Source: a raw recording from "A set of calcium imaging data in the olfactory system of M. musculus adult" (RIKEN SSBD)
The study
In vivo two-photon GCaMP imaging of sensory neurons, their axon terminals in glomeruli, and mitral/tufted cells, comparing activity during nasal airflow and during odors at several dilutions.

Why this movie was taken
It is one trial of a concentration series with octylamine, 'Pna' (probably phenethylamine) and blanks. The mouse is alive and tracheotomized, with artificial sniffing (one cycle per 0.6 s, inferred). GCaMP3 reports calcium in mitral/tufted cells (dendrites in glomeruli, inferred). Both panels show the same 509 x 24 µm strip, 0.66 µm per pixel. Top: fluorescence in gray, fixed contrast, lightly smoothed. Bottom: dF/F against the mean of 48-53 s, 4 µm blur: black no change, red +30%, yellow +80%, white +150% or more, blue -25%, cyan -50%. There are 207 frames, 0.106 s apart, each the mean of 3 scans, covering 48.0-69.8 s of a 73 s recording. Stimulus times were not recorded; odor onset near 55 s is only inferred. No motion or bleaching correction; detector offset not subtracted.

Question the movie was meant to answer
Does mitral/tufted calcium signal change around odor presentation, and if so where along the strip, when, and in which direction?

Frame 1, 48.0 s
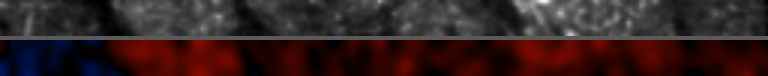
In the mouse olfactory bulb, mitral and tufted cells send their apical dendrites into glomeruli, where they receive glutamate from the axons of sensory neurons that, in general, share one odorant receptor. Local interneurons around and within the glomeruli inhibit these dendrites, so an odor can raise or lower their firing. GCaMP3 reports the calcium that enters with spikes and synaptic input, with a lag that smooths individual spikes. The strip crosses several patches of fine, mottled neuropil, probably dendritic tufts of about five or six glomeruli, separated by darker gaps that may hold periglomerular cells or vessels. Artificial sniffing draws air through the nose, and airflow alone can drive sensory neurons mechanically. The trial asks how octylamine, an amine, changes that ongoing activity in each glomerulus.

The odor has probably not arrived, yet the tufts are not at a uniform level. Calcium in the second patch from one end is about 11% above its 48-53 s mean, the brightest patch is about 9% above, the others about 5%, and the end patch about 3% below. This suggests ongoing, glomerulus-specific activity, perhaps tied to sniffing, although one frame cannot separate sniff phase from slow drift, tissue movement or noise.

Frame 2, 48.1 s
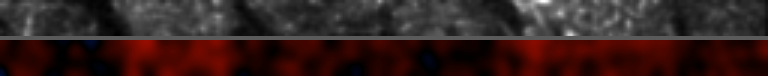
The tufts appear to hold their pre-odor activity, with no clear event in this tenth of a second, about one-sixth of the inferred sniff cycle. Calcium in the second patch and the brightest patch stays above the 48-53 s mean. That persistence fits either sustained firing or the slow decay of GCaMP3, which typically takes several hundred milliseconds and so would outlast a brief burst.

The end patch moves from slightly below its mean to about its mean or a little above, so its low level in the first frame was not a lasting glomerular state. A synchronized burst of input from airflow-driven sensory neurons could raise dendritic calcium this fast, but so could a small tissue shift or photon noise in such a dim patch. Small dips within the middle patches are no larger than this flicker and need not mean inhibition. A rise repeating every 0.6 s would favor sniff coupling.

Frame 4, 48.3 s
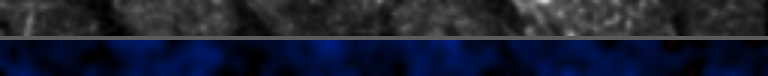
Calcium in the mitral/tufted tufts falls together along the strip, from mostly above the 48-53 s mean to about 3-7% below it within 0.2 s. The second and brightest patches start near +11% and +9%, are close to the mean by 48.2 s, then drop below it. The middle patches cross their means slightly first, perhaps only because they started lower.

Firing sustained through this interval, which I considered earlier, now looks less likely. One explanation is the falling phase of a shared airflow-driven cycle: sensory input wanes, local inhibition may curb firing, and calcium is cleared. A sag below the mean would then be a trough, not necessarily odor inhibition, since the mean averages over many sniffs. Yet this is quick for GCaMP3, and so uniform a drop could also come from axial tissue movement or altered light collection. Fine structures barely shift sideways, which argues only against lateral motion. Recovery at the next cycle would support sniff timing, though movement locked to airflow could mimic it.

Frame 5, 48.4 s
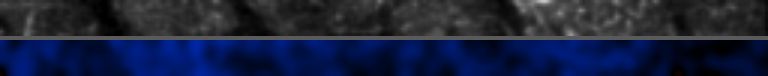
Calcium keeps falling in most mitral/tufted tufts, most clearly in the second patch, which goes from about 6% to about 11% below its mean, and also in the brightest and end patches. This fits a shared lull between airflow-driven bursts: with less sensory input, and perhaps some local inhibition, less calcium enters while pumps and exchangers clear what remains.

The glomerulus at the strip's far end, beyond the brightest, has stopped falling. Its tuft holds about 3% below its mean while its neighbours sink, so it may have reached its trough already. Glomeruli can differ in sniff phase, so this one may run slightly ahead, or it may simply be weakly driven and have less to lose. A difference this small, seen once, does not rule out a simple loss of light collection, uneven axial movement or noise in this dim tuft. Recovery of the others within the next few tenths of a second would support sniff timing.

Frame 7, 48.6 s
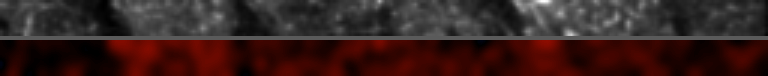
Calcium in the mitral/tufted tufts rebounds along most of the strip, as expected if airflow paces these glomeruli. The second patch climbs from about 11% below its mean, through +3% at 48.5 s, to about 11% above it. The middle and brightest patches follow more modestly, to +7-8%. With high calcium at 48.0 s, a trough near 48.4 s and high calcium again now, the timing fits one 0.6 s sniff. Probably a new inhalation excites the sensory neurons, whose glutamate depolarizes the tufts and lets calcium in.

The end patch lags: it is still about 5% below its mean at 48.5 s and has only now passed it. It also trailed its neighbours at 48.0 s, so its input may arrive later in the sniff, which one repeat cannot establish. The far-end tuft, which stopped falling early, rises along with the rest and only to about 5%, so weak drive explains it as well as early timing.

Airflow-locked movement remains possible, especially as some of the strongest increases lie at patch margins. With the odor probably still absent, this looks like baseline modulation.

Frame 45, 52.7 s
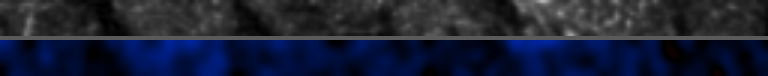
The mitral/tufted tufts are still in their sniff-paced baseline. The low calcium at 52.7 s is a trough, not a new inhibited state: most patches are also low at 52.0 s, the second patch reaches about 9% above its mean at 52.2 s, and every patch is low again by 52.6 s. The rhythm has repeated every 0.60 s since the first sniffs with similar swings, which supports airflow-driven input well before the inferred odor onset.

The glomeruli keep slightly different phases. The end patch peaks at 52.3 s, one frame after its neighbours, and stays partly raised at 52.4 s when they have fallen; over many sniffs it trails the second patch by about 80 ms, which makes its lag a repeatable property. The far-end tuft swings only about half as much as most and runs slightly ahead, by roughly 15-20 ms. Receptor-specific airflow sensitivity or local inhibition could set these offsets. Uneven airflow-locked axial movement could too, since the end patch's modulation is strongest along one bright process, although the tissue barely moves sideways.

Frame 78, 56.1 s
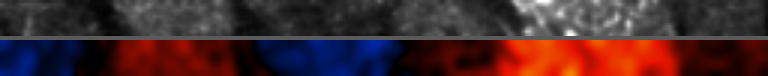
The mitral/tufted tufts have left their shared baseline and now respond glomerulus by glomerulus, as expected if octylamine has arrived, though stimulus time was not recorded. The change starts abruptly at 55.1 s on the upstroke of a sniff: from a shared trough at 55.0 s, calcium in the brightest glomerulus reaches +54% and in the second +34% within 0.3 s. Probably odor-activated sensory neurons add glutamate with each inhalation, and slow calcium clearance helps hold the floor up. In the next sniff the brightest cycles between about +27% and +65%, and the second between about +13% and +45%, a larger swing than before as well as a higher floor. The fourth and far-end tufts jump to about +20-24% in that first sniff, then drop to peaks of +13-17%, so fast adaptation or recruited inhibition may trim them.

The third tuft goes the other way. It still makes a small rise in the first sniff, then stays below its mean through the next. The end patch is held down from the first odor sniff, to about -11%, and barely regains its mean at 55.9 s. Interneurons driven by active glomeruli may inhibit these tufts, or the odor may weaken their sensory input. Sustained opposite changes with stable fine structure make shared movement unlikely.

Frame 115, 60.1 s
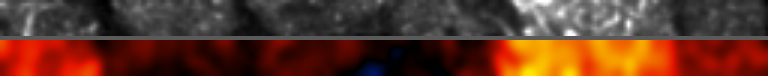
The octylamine-period response has been redistributed among the mitral/tufted tufts. The end patch has reversed: still dipping to about -9% at 56.2 s, it passes its mean near 56.5 s, and from about 57 s its calcium stays above it, reaching about +11 to +33% over the latest sniffs. It still peaks and bottoms roughly 0.1 s after the second patch, so its lag survives the reversal, and the weakly responding third and fourth tufts now also run about 60-70 ms late. The third tuft's suppression has lifted, leaving it between about -3% and +10%, and the second has lost its raised floor sniff by sniff, from peaks near +40% to a swing between about -12% and +12%. The brightest glomerulus stays strongly driven but sags slowly, its peaks easing from about +70% at 56.5 s to about +60% and its troughs from about +37% to +26%.

Waning inhibition, perhaps with slowly building sensory input, could release the end tuft, while adaptation or new inhibition quiets the second. A rebound after odor offset is unlikely while the brightest tuft is still excited at every sniff. Sharp processes and puncta in the end, second and third tufts could reflect higher calcium or a slight depth shift, which would not readily explain the second tuft's steady decline.

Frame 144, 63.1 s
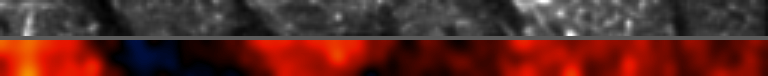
The mitral/tufted tufts pass through an abrupt, strip-wide reorganization and end with a pattern nearly opposite to that at 56 s. In the sniff at 61.1-61.3 s, calcium in the third tuft leaps from about -4% to +23%, the end patch from about +9% to +45%, and the fourth and far-end tufts to +15% and +26%. One sniff later, at 61.9 s, they reach their highest levels, +45%, +49%, +27% and +36%. The brightest glomerulus still cycles between about +27% and +61% throughout, and only then loses its drive, peaking at +35% at 62.4 s and +25% at 63.0 s. The second never joins: its floor sinks from about -15% to -23% by 62.8 s while sniff-locked rises continue, so airflow still reaches it.

This fits octylamine beginning to leave. Falling concentration, or a change in airflow as delivery ends, could release the third and end tufts from inhibition before the strongly driven glomerulus loses its input; simple rebound after the odor has gone fits less well, since that glomerulus is still fully driven when the burst begins. Adaptation or lingering inhibition may hold the second down. At 63 s the third still cycles from about +12% to +28% and the end patch from about +17% to +35%. The third's gain is strongest at a sharp punctum, so a depth shift may contribute, but it would not readily explain rises in four tufts beside a fall in the second.

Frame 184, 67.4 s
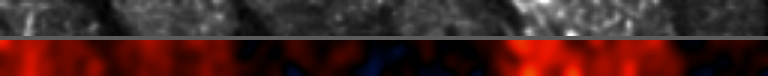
The mitral/tufted tufts first settle toward sniff-paced baseline, then the two glomeruli that octylamine excited earliest begin to rise again. By 64.0-65.2 s the brightest tuft's response has gone: it cycles only between about -6% and +15%, around its 48-53 s mean. From about 65.4 s its peaks climb sniff by sniff, from +20% to +31% at 67.3 s, with troughs still near +4%. The second tuft loses its suppression and follows, from peaks of +8-12% to about +20%. The third loses its extra calcium and swings between about -5% and +6%, and the fourth and far-end tufts again straddle their means. The end patch declines but still cycles from about +7% to +23%.

So the strong odor-period states were transient, probably because octylamine left, although the offset time is unknown. The renewed rise in the brightest and second tufts, while the others stay flat, suggests rebound excitability, odor trapped in the mucus, or stronger airflow drive in those glomeruli. The brightest tuft's margin and puncta rise most, so a small depth shift may add to it.

Sniff timing has also moved. The end patch now follows the second by only about 10-15 ms, and the third, fourth and far-end tufts peak slightly before it. Their timing therefore depends on recent activity as well as airflow.

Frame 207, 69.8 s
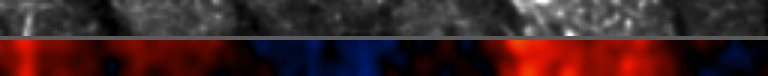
The mitral/tufted tufts keep the sniff-paced state reached by 67.4 s, and the lower calcium in several tufts now is mostly a falling phase, not renewed inhibition. Within one sniff, all tufts are low at 69.4 s. The second then climbs from about -4% to +24% by 69.6 s, and the brightest from about +9% to +36%, probably as a new airflow-driven burst of sensory input arrives. The third reaches only about +5% and is already about 4% below its mean by 69.8 s. The end patch peaks at 69.7 s, but it reaches its trough together with the others and averages only about 10-20 ms behind the second, so most of its former lag is gone.

The brightest tuft's calcium is still creeping up: its peaks rise from about +31% to +36% and its troughs from about +4% to +9%. The second also stays above its old range. Rebound excitability, lingering odor or strengthened airflow drive could sustain both, though puncta staying high at the brightest tuft's trough keep a small depth shift possible. The end patch's bright process falls to about +6% at 69.4 s and regains +29%, so a fixed shift alone cannot explain its signal.

Across this trial, the odor response appears glomerulus-specific in sign and timing, superimposed on persistent airflow modulation; linking it firmly to octylamine needs stimulus times and repeated trials.

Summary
Sensory axons excite mitral/tufted dendrites in each glomerulus, local interneurons inhibit them, and GCaMP3 reports the resulting calcium. From 48 to 55 s, the tufts rise and fall every 0.60 s, as expected if artificial sniffing paces sensory input, partly through mechanosensation [PMC7378796]; the end tuft lags by about 80 ms. At 55.1 s, on a sniff upstroke, the brightest and second tufts jump, while the end and then the third are held down. The brightest stays raised with sniff ripples until about 62 s, sagging slowly; the second loses its gain by about 59 s, while the end tuft rises from 57 s. At 61.1-61.9 s the third, end, fourth and far-end tufts surge together, before the brightest loses its drive, and the second sinks to -23%. The brightest is back at its mean by 64-65 s; then it and the second climb again while the third, fourth and far-end tufts stay near baseline.

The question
Largely answered for this trial. Calcium changes clearly near the inferred onset, in different directions along the strip. The brightest tuft reaches about +54% within 0.3 s and +70% at 56.5 s. The second peaks at +45%, then falls below its mean by 61-63 s. The third and end tufts drop first (to about -9% and -11%), then reach +45-49% at 61.9 s. The fourth and far-end tufts show brief rises of +20-24% at onset and +27-37% at 61.9 s; the far-end stays weakly raised between. In a blank trial of the same field, the fourth and brightest tufts also rise by about 20-28% on average from about 56 to 62 s, so carrier air, solvent or residual odor contributes. That blank lacks the second tuft's response, the early suppression and the later surge in the third and end tufts. At octylamine 1:900 the brightest and second tufts again jump and the second later falls, supporting an odor effect there. Single trials without stimulus times still cannot exclude some depth shift; lateral drift is well under 1 µm.

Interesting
1. Response sign reverses in both directions: the second tuft goes from raised to suppressed, the third and end tufts from suppressed to raised. At 1:900 the third is raised while the brightest is still driven, from about 59 s, so stronger odor may suppress it longer; other mitral/tufted glomeruli can switch sign with concentration [PMC11908152]. The 61.1 s surge would then be release as octylamine falls. Confident of the pattern, unsure of the cause. Test with repeated timed trials, sensory-axon imaging and local GABA receptor block.

2. The end tuft's lag persists through its reversal but shrinks to about 10-15 ms after 64 s, while the fourth and far-end tufts come to lead the second by about 45-60 ms. In the blank these offsets stay at about 80 ms for the end and near zero to 20 ms for the others. Sniff phase therefore seems to be reset by recent odor activity. Moderately sure, as the shifts are below one frame but repeat over sniffs. Test with faster imaging, recorded airflow and changed sniff rates.

3. The brightest tuft rises again from about 65.4 s, with the second. The same late rise follows octylamine 1:900 but not the blank, where the brightest stays below its mean, so a chance depth shift is less likely. Rebound, odor re-release from mucus or strengthened airflow drive could explain it. Moderately sure it is neural. Test with longer recordings, repeated blanks and a calcium-insensitive reference fluorophore.

